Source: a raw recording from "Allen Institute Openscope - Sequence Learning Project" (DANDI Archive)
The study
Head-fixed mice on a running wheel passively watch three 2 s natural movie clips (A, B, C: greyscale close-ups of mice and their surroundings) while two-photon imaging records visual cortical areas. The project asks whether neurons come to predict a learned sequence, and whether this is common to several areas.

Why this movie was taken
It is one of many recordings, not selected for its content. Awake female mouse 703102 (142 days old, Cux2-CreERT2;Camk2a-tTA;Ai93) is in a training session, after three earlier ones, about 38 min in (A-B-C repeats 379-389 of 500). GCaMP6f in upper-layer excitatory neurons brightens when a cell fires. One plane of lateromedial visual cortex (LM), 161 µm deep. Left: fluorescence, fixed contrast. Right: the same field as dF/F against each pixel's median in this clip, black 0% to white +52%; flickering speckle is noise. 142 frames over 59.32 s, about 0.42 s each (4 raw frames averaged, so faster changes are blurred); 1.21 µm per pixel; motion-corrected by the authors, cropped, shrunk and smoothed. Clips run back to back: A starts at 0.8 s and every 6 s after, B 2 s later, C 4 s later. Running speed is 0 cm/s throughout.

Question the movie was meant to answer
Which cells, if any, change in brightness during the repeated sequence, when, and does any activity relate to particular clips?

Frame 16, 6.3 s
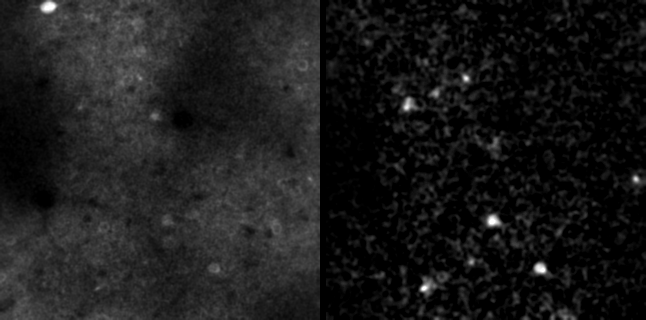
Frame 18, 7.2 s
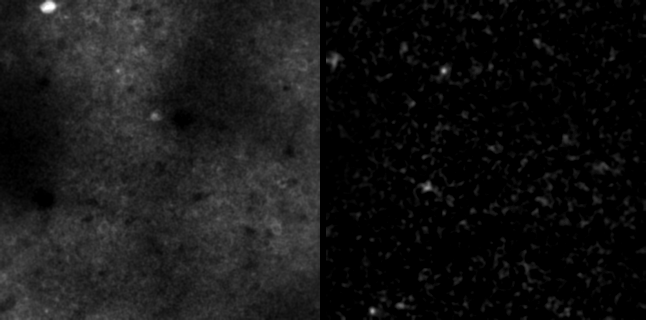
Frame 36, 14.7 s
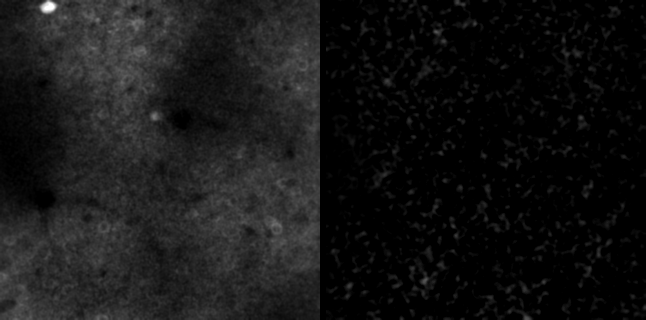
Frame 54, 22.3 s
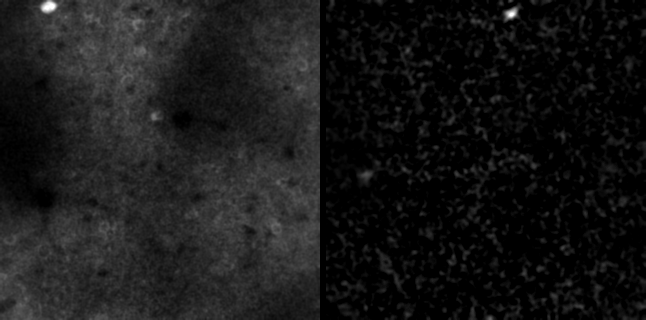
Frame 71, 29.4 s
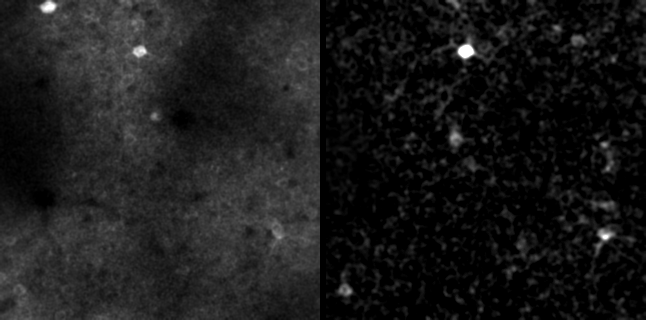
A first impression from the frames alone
A neuron marks every change from B to C, and its drive may begin before B ends. According to the notes this cell peaks at all ten B-to-C changes. The sheets show it strong at 5.0 s and 16.8 s and already weakly raised at 28.6 s, 0.2 s before C begins; the notes also have it rising at 10.5 s, 0.3 s before C. A visual response to C's first frame cannot explain a rise before C. Late-B content, an elapsed-time signal or learned anticipation of the change all remain possible. The random-order session quoted in the summary favours late-B content, but it was eight days earlier and the mouse was running. A cell that signals the last moments of a clip whatever follows would be a useful segment-end signal.

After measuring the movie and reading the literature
Neuron marks the end of clip B
One visual-cortex neuron fired at 24 of 25 endings of movie clip B across three sessions, including all five in random order before clips A, B or C, so it most likely responds to B's last images rather than signalling that clip C is coming.

Tests that could not be run come first. No movie offered shows this field before A-B-C training, B followed by grey, or B frozen or truncated, and unaveraged frames are not available. Learned anticipation and a response to B's disappearance are therefore disfavoured, not excluded.

The observation holds for one cell. It brightens at 10 of 10 B-to-C changes and at 0 of 19 other boundaries. Movement is at most 0.15 px and the signal has the shape of a soma with a dendrite. Averaging four raw frames could not produce the clip-locked firing, but it could produce the apparent rise before C: a 0.42 s bin stamped 0.3 s before C may reach past C's first image. Fitted onset is -0.06 s from the end of B, with an interval (-0.10 to +0.08 s) that includes zero.

Other neurons serve as a clock. The target leads a cell that answers C by 0.28, 0.34 and 0.26 s in the three sessions, intervals all above 0.1 s. The fastest onset-locked cell found narrows the lead to 0.14 s (0.04-0.50). Drive from before the change is therefore likely, not proven.

The same neuron is found in both other movies of this mouse. It fires at 9/10 ends of B on day 136. In random order it fires at 5/5, before A three times, B once and C once, at 0/24 other boundaries, and at 0/6 C's not preceded by B. In total that is 24/25 against 0/62. It is not a response to C, nor a general end-of-clip or elapsed-time signal. The first reader's alternative, late-B content, is the best supported.

The field gives context. Of 22 strongly locked cells, 17 keep their clip and phase in random order; five, including the vessel-side cell, do not meet the criterion. Several cells have fitted onsets through late B. This cell looks like one member of such a set, tuned to B's last few hundred milliseconds. That cause is inferred; the images were not seen. The vessel-side cell is a later, less reliable partner (8/10) whose drive stays undecided.

Onset shows no change over eight days, but the test would miss shifts below 0.1-0.2 s. The response was no smaller in random order, though the mouse was running.

No paper for this dandiset was found. Brief movie fields in mouse visual cortex are published (PMC10619982), as is their stability in movie time across weeks (PMC8397750). What is left is one further example in LM.

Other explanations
(1) Response to C's first image: 0/6 C's not after B, and 4/4 B's followed by A or B still evoke it. <0.01.
(2) End of any clip, any change, or elapsed time: 0/24 non-B boundaries in random order. <0.01.
(3) Response to the change away from B (loss of B's last image): NOT excluded. B always gives way abruptly to a clip, never to grey, in these movies. For: absolute onset interval includes the change; lead over the fastest onset cell only 0.14 s (0.04-0.50). Against: 0.26-0.34 s lead over C-onset cells in three sessions. About 0.12.
(4) Learned anticipation of C triggered by late B: NOT excluded by random order, which followed 500 A-B-C repeats, since a prediction could be issued whatever follows. Against: no detectable onset change between day 134 and day 142 (difference 0.00 s, 95% -0.16 to +0.10) or day 136 (0.00, -0.18 to +0.08), a weak test that would miss shifts below about 0.1-0.2 s; response no smaller in random order (0.69-0.88 against 0.36-0.65), though running confounds that. About 0.04.
(5) Motion, bleed-through or saturation: a check. <0.01.
Vessel cell: undecided between late B and the change. It is weak at random-order B ends (0.17, 0.25, and 0.04-0.09 at three).

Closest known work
Nearest, passages read: PMC10619982: brief repeatable movie fields in 97% of thalamo-cortical neurons of mice passively watching a movie, V1 median 0.16 s, and scrambling frame order abolished hippocampal but not visual-cortical selectivity. Same phenomenon; differs in using V1 and AM-PM and one movie, not LM and clips in varied order. Left as new: only one further example in LM, with the field at a clip's end.
PMC8397750 (passages read): two-photon V1 layer 2/3, sparse episodes precise in movie time across weeks with unstable gain; here one LM cell over eight days.
PMC10849505 (passages read): V1 layer 2/3 with trained grating sequences; after training more cells are active near onset or just before the next element; no obvious latency shift on substitution or omission. Differs in stimulus and area; learning was not tested here.
PMC8169103 (abstract only): human fMRI anticipation on repeated movies.

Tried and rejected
Frame stamps alone were rejected as proof of a rise before C, because the bin convention is not stated. The first onset scan printed nothing and was redone. Its intervals were too narrow because one kernel was assumed from a coarse grid; it also put the target 0.06-0.09 s later in random order than in training, which would fit learning, but the finer fit with event bootstrap shows no difference (wide intervals). My earlier wording that the drive starts before B ends 'however the stamps are defined' was too strong and is withdrawn. The search in other mice finds the target in all three sessions of this mouse, but uses display-scaled dF/F and may miss weak cells. Cell identity across sessions rests on image registration (peak correlation 0.48-0.51, at most 0.08 for flipped controls) and local soma match.

